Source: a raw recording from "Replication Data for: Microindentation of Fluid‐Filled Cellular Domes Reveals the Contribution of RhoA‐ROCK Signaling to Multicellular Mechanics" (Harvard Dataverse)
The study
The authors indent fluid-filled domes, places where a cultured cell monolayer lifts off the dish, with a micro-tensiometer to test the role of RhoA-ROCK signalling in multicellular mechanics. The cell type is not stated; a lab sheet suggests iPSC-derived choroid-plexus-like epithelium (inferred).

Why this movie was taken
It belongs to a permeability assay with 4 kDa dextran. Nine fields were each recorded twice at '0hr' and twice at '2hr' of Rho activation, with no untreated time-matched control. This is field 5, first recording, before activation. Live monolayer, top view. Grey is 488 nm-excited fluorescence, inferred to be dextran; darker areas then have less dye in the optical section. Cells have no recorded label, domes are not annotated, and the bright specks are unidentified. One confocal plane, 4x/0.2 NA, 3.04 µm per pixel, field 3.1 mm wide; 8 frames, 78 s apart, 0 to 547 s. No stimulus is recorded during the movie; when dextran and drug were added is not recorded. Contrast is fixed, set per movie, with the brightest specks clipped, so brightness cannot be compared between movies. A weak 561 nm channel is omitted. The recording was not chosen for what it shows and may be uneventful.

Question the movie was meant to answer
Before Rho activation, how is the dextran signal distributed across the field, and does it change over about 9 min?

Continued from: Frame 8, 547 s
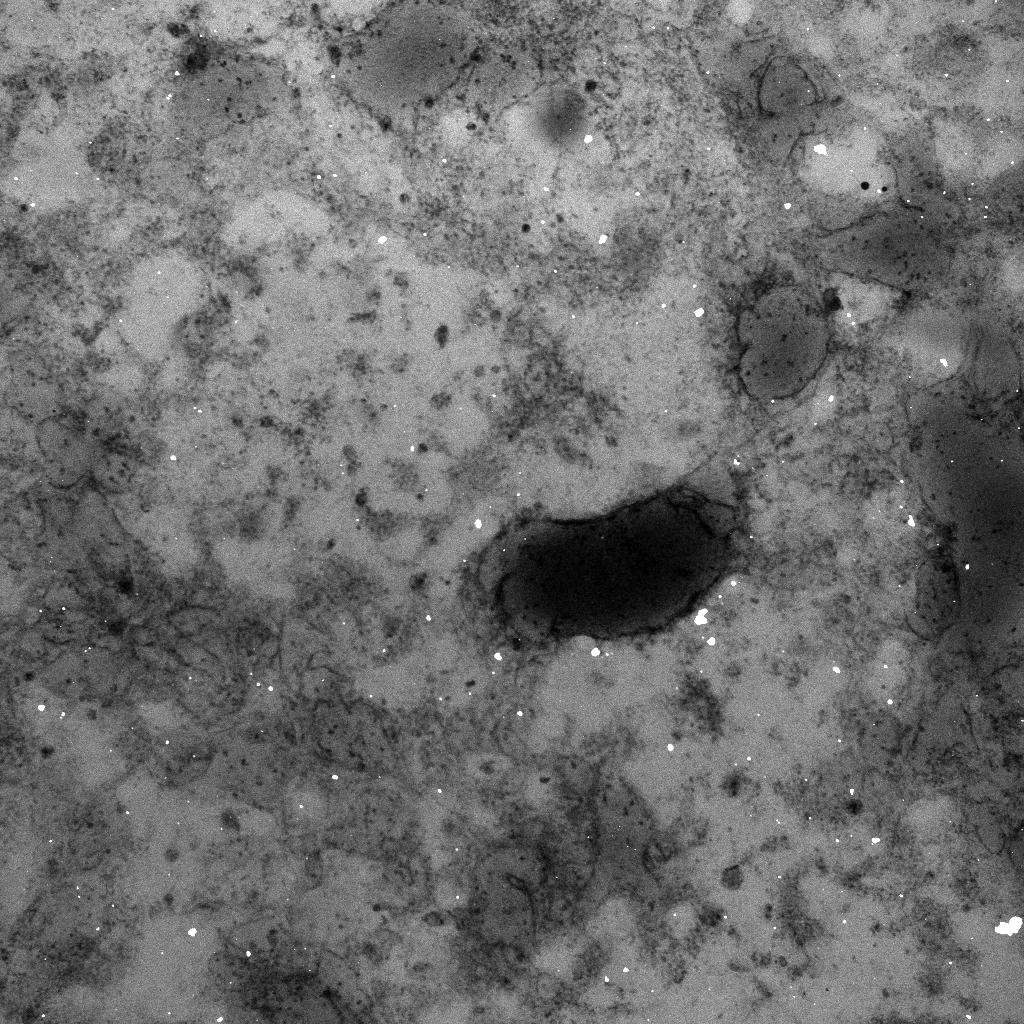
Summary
The cultured sheet is probably a choroid-plexus-like epithelium. Domes form in cultured epithelia when cells pump ions and water toward the dish and stretched, actomyosin-supported cells balance the pressure [PMC10690596]; RhoA-ROCK regulates that tension. Choroid plexus normally secretes apically [PMC5508927], so how fluid would reach the space under this sheet is an open question. If the grey signal is dextran, it maps where dye can go.

At 0 s one elongated compartment, about 0.8 mm long, holds little dye inside a sharp, folded margin. A second dark region lies at the field's edge, and several outlined areas are intermediate. All keep their shape, and their signal rises by no more than about 2% of the field's typical level by 547 s, with no visible filling, collapse or contraction. Free dextran could diffuse roughly 300 to 400 µm in that time, so a barrier is likely, most simply a sealed dome wall, though a dense cell mass remains possible.

Loose material moves meanwhile. The largest clump goes fastest between 78 and 156 s (about 250 µm) and later turns repeatedly. Another clump reaches the compartment's margin by 234 s and stays there, loosely caught. Most mobile specks creep slowly in one shared direction, opposite to the largest clump, with irregular jumps on top. Fluid flow is likely, source unknown.

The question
The movie answers this clearly for the visible pattern but only partly for permeability. Before Rho activation, dextran is widespread but patchy: about a tenth of the field's typical signal in the elongated compartment's core, about a third at the edge region, roughly 60 to 90% in the outlined areas, and mottled elsewhere by probable cells or debris. The 0, 313 and 547 s frames show this pattern essentially unchanged; what changes is the position of clumps, specks and a small dark body.

Stability does not prove tight junctions throughout. Intermediate areas may have equilibrated earlier, and one thick optical section cannot separate dye concentration from height. The faint rise in the dye-poor areas, of similar size in the intermediate ones, could be slow leakage or instrument drift. With no recorded dye-addition time and no absolute intensity scale, no leak rate follows.

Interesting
1. Neighbouring outlined areas exclude dye to different degrees, and each keeps its own level for nine minutes. They could be domes differing in past leakage, or only in height. Between 313 and 391 s a bright speck crosses the edge region's margin and lies over its dye-poor side, so dyed medium probably lies above it, which favours height for at least that region. A z-stack with a dextran time course from addition, plus ZO-1 staining, would separate these.

2. The elongated compartment's margin is folded at both ends, and branching dark lines cross the sheet elsewhere. A fully inflated wall should be smooth, so the folds may mean slack or a partly deflated dome; the lines may be wrinkles or elongated cells. This is a tentative reading. Membrane and actin imaging in 3D, then inhibiting ion transport to deflate domes, would test it.

3. A small, dye-excluding round body ends roughly 200 µm from where it began, with its largest step, about 90 µm, between 156 and 234 s. It is confidently unanchored, but it could be a shed cell, debris or even a droplet. Nuclear and viability dyes would identify it. The nine fields may have been imaged in rotation, in which case stage travel between frames could stir the medium. Repeating with a stationary stage, controlled temperature and cilia staining would help find what drives the flow.

